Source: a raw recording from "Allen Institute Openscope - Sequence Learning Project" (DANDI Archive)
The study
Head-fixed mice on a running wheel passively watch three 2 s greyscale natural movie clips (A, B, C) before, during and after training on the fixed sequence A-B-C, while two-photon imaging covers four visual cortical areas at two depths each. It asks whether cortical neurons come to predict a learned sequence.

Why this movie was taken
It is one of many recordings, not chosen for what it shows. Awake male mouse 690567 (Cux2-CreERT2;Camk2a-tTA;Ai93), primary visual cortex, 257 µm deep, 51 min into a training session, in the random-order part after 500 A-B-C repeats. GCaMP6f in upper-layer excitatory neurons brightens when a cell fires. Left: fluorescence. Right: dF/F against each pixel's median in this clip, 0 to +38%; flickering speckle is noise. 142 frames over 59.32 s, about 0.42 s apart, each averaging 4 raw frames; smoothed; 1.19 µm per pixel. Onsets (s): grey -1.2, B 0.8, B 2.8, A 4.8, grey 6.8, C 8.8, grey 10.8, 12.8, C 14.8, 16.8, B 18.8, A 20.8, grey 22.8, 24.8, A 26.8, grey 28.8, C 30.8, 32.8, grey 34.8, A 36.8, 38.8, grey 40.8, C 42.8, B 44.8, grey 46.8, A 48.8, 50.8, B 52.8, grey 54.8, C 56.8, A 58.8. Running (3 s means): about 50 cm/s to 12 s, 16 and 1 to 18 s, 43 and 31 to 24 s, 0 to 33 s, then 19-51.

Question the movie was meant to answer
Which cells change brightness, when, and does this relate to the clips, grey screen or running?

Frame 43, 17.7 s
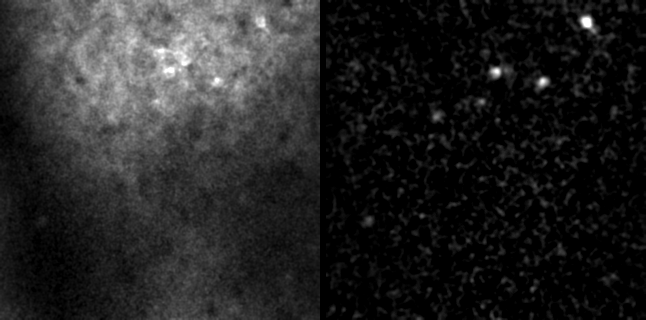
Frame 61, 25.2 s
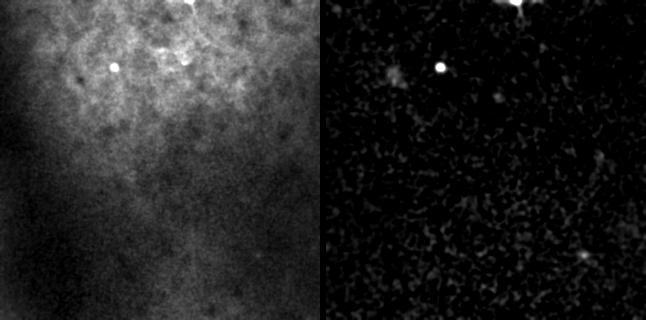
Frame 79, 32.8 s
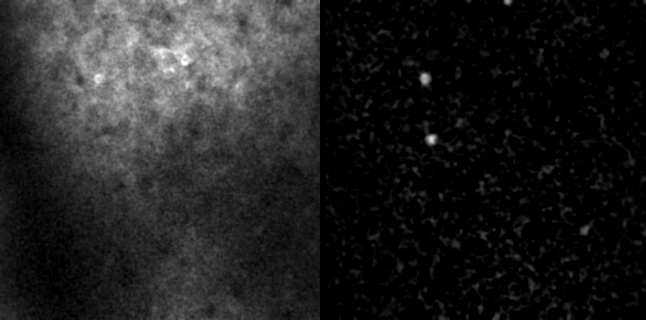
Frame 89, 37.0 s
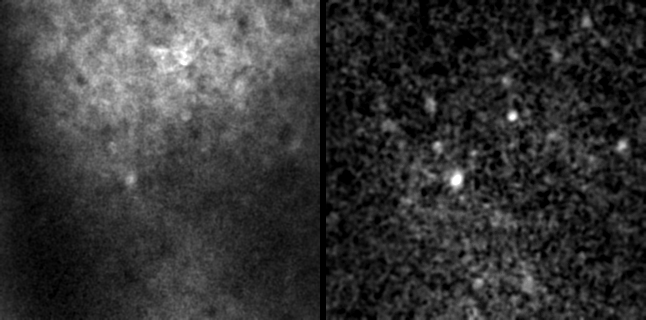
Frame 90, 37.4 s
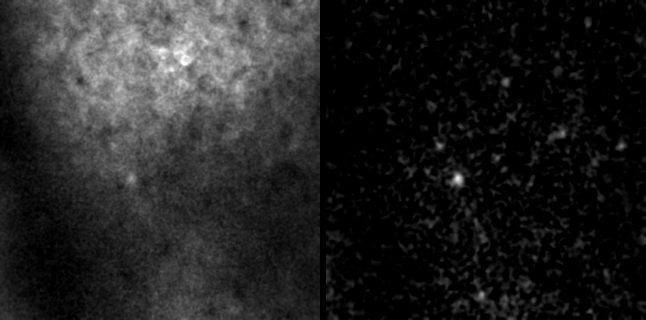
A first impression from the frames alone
C responses may switch on at different running speeds in different cells. Seen: the corner cell fires in the four Cs from 14.8 to 34.8 s, when the mouse is slow, still or just restarting. The trio is strong mainly at 17.7 and 31.6 s, when it is nearly still, weaker at 33.7 s as running resumes, and represented by one member at 44.2 s, near 20 cm/s. All are dark in the Cs at 8.8 and 56.8 s near 50 cm/s. All but one of the seven presentations come directly after grey or C alike in both groups, so the preceding stimulus is a poor explanation. Inference: running suppresses these cells with different sensitivity. In many other recordings running increases V1 visual gain, so loss of a response at high speed is the less expected direction.

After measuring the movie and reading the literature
Which cells answer clip C depends on state
A nerve cell in mouse visual cortex answered one film clip in only four of seven showings, when the mouse was slow, still or restarting, but in another recording it ignored all seven showings to a still mouse, so running speed alone does not decide, and a wider change in the responding cells between running and resting matches what is already known.

The events reported are real, but the proposed cause is not supported. Eye position, pupil, frame-level speed and the rest of the session were not available, so no cause could be tested directly.

On the fluorescence panel the corner site responds in 4 of 7 C presentations, reaching 39-45% about one second into the clip, and gives 6% or less in the other three. The trio is strong at 17.7 and 31.6 s and patchy elsewhere. All seven Cs follow grey or C. The corner spot is probably two touching cells, a and b. Focus and alignment match between running and rest. Frame averaging and median-based dF/F would not produce a response in four Cs and remove it in three, but a one-minute excerpt leaves speed and time entangled.

Within the movie, speed thresholds fit poorly: the corner site is full at 19 cm/s and nearly silent at 22, and the trio is silent, then strong, in one 1 cm/s bin. In a session three days earlier cell b responded in 3 of 5 Cs, at 23, 0 and 0 cm/s, and failed at 26 and 36-43; cell a responded clearly in 1 of 5. In a session with the mouse still throughout, cell a responded in 0 of 7, though it fired in an A. Stillness is therefore not sufficient. Running suppression is not excluded: cell a has 0 responses in 3 Cs at 36 cm/s or more, against 5 of 16 slower, too few to decide. Changes over days or in depth could also matter.

A broader pattern fits better. For C, population responses are more alike when speeds are alike (main p = 0.006; 0.011 after dropping handpicked and bright cells; second mouse p = 0.010). The support is limited: 4 of 9 uncorrected clip-by-movie tests reach 0.05, the third movie falls to p = 0.083 without back-to-back pairs, and shifting the speed trace gives 0.05, 0.05 and 0.10. The match between the two fastest Cs, 48 s apart, drops from 0.32 to 0.21 without one running-active cell. Similar fractions of cells respond fast and slow, as expected if different cells respond, rather than fewer. Arousal and gaze shift remain equally open causes.

This is ordinary. Behavioural state is known to change the similarity of mouse V1 movie responses, with units modulated both ways (PMC9481246). Cells negatively tuned to running are common in V1 (PMC8967903), and movie episodes keep their time but vary in gain (PMC8397750). The record reports none of this, and no dataset paper was found.

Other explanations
1. Running does suppress these cells (about 20%). For: 4 of 4 against 0 of 3 in main; and across the three same-mouse movies cell a gives 0 of 3 at 36 cm/s or more against 5 of 16 at 26 or less. So no counterexample exists at high speed. Against: 5/16 against 0/3 is no evidence either way (exact chance of 0 of 3 about 0.38), stillness was not sufficient in 7 of 7 Cs of rec_16015508, and the two groups' different 'switch-on speeds' fail within main. Changed tuning over days or a plane shift (257, 265, 267 um) could rescue it.
2. Gaze shift with running. A part of the best explanation, possibly the main part: it predicts a change of cells at similar total activity. Untestable here.
3. Slow drift in time. The corner Cs are contiguous, so drift is not excluded for that cell. For the population in main, similarity follows speed difference (r -0.82) more than time difference (-0.25), a check.
4. Chance and selection: 49 of 94 ROIs respond to no C and 7 to three or more. Drift plus chance about 15%; stronger for the trio than for the corner cell.
5. Focus or motion: rejected.
6. Preceding stimulus: five Cs after grey had mixed outcomes; not an explanation.

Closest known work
Nearest: PMC9481246 (eLife 2022, passages opened). Similarity of mouse V1 responses to repeats of one natural movie depends on behavioural state (pupil, running), stimulus and behavioural modulation are independent across units, and some units are negatively modulated; eye position is examined in supplements. Same: the population result here. Differs: Neuropixels and a 30 s movie, not 2 s clips after sequence training. What is left as new is only the setting.

PMC8967903 (Nat Commun 2022, passages opened): Allen two-photon data; V1 has many cells tuned positively and negatively to running, and all regions include non-monotonic cells, also with natural stimuli. Same: cells less active when running are ordinary. Differs: not clip-locked.

PMC8397750 (Nat Commun 2021, passages opened): layer 2/3 movie responses are sparse episodes, precise in time, unstable in gain over weeks. Differs: not tied to running.

PMC8397766 (Nat Commun 2021, passages opened): movie responses drift across sessions, with pupil and eye-movement controls.

PMC5289925 (Cell Rep 2017, abstract only): most neurons keep a stable, distinct degree of locomotion modulation over 14 days; a lead that fits rival 1 better than my reading.

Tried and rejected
Focus or xy shift with running: none. Total activity loss with running: not seen. Preceding stimulus: not explanatory. Corner spot as one cell: replaced by a probable pair. Trio as a unit: rejected. Generic running activity as the whole population effect: rejected only in part; different clips in the same state correlate at 0.02-0.03 but one bright running-active cell inflates the fast-fast match. Similarity between Cs in rec_16015508 is near zero, but 493 ROIs passed the display threshold there, many probably noise, so it is not used. Averaging and excerpting: four-frame averaging blurs timing to 0.42 s; dF/F against the clip median could hide a cell active most of the time; neither would make responses appear in four Cs and vanish in three. The one-minute excerpt does limit every speed comparison and makes speed and time overlap.

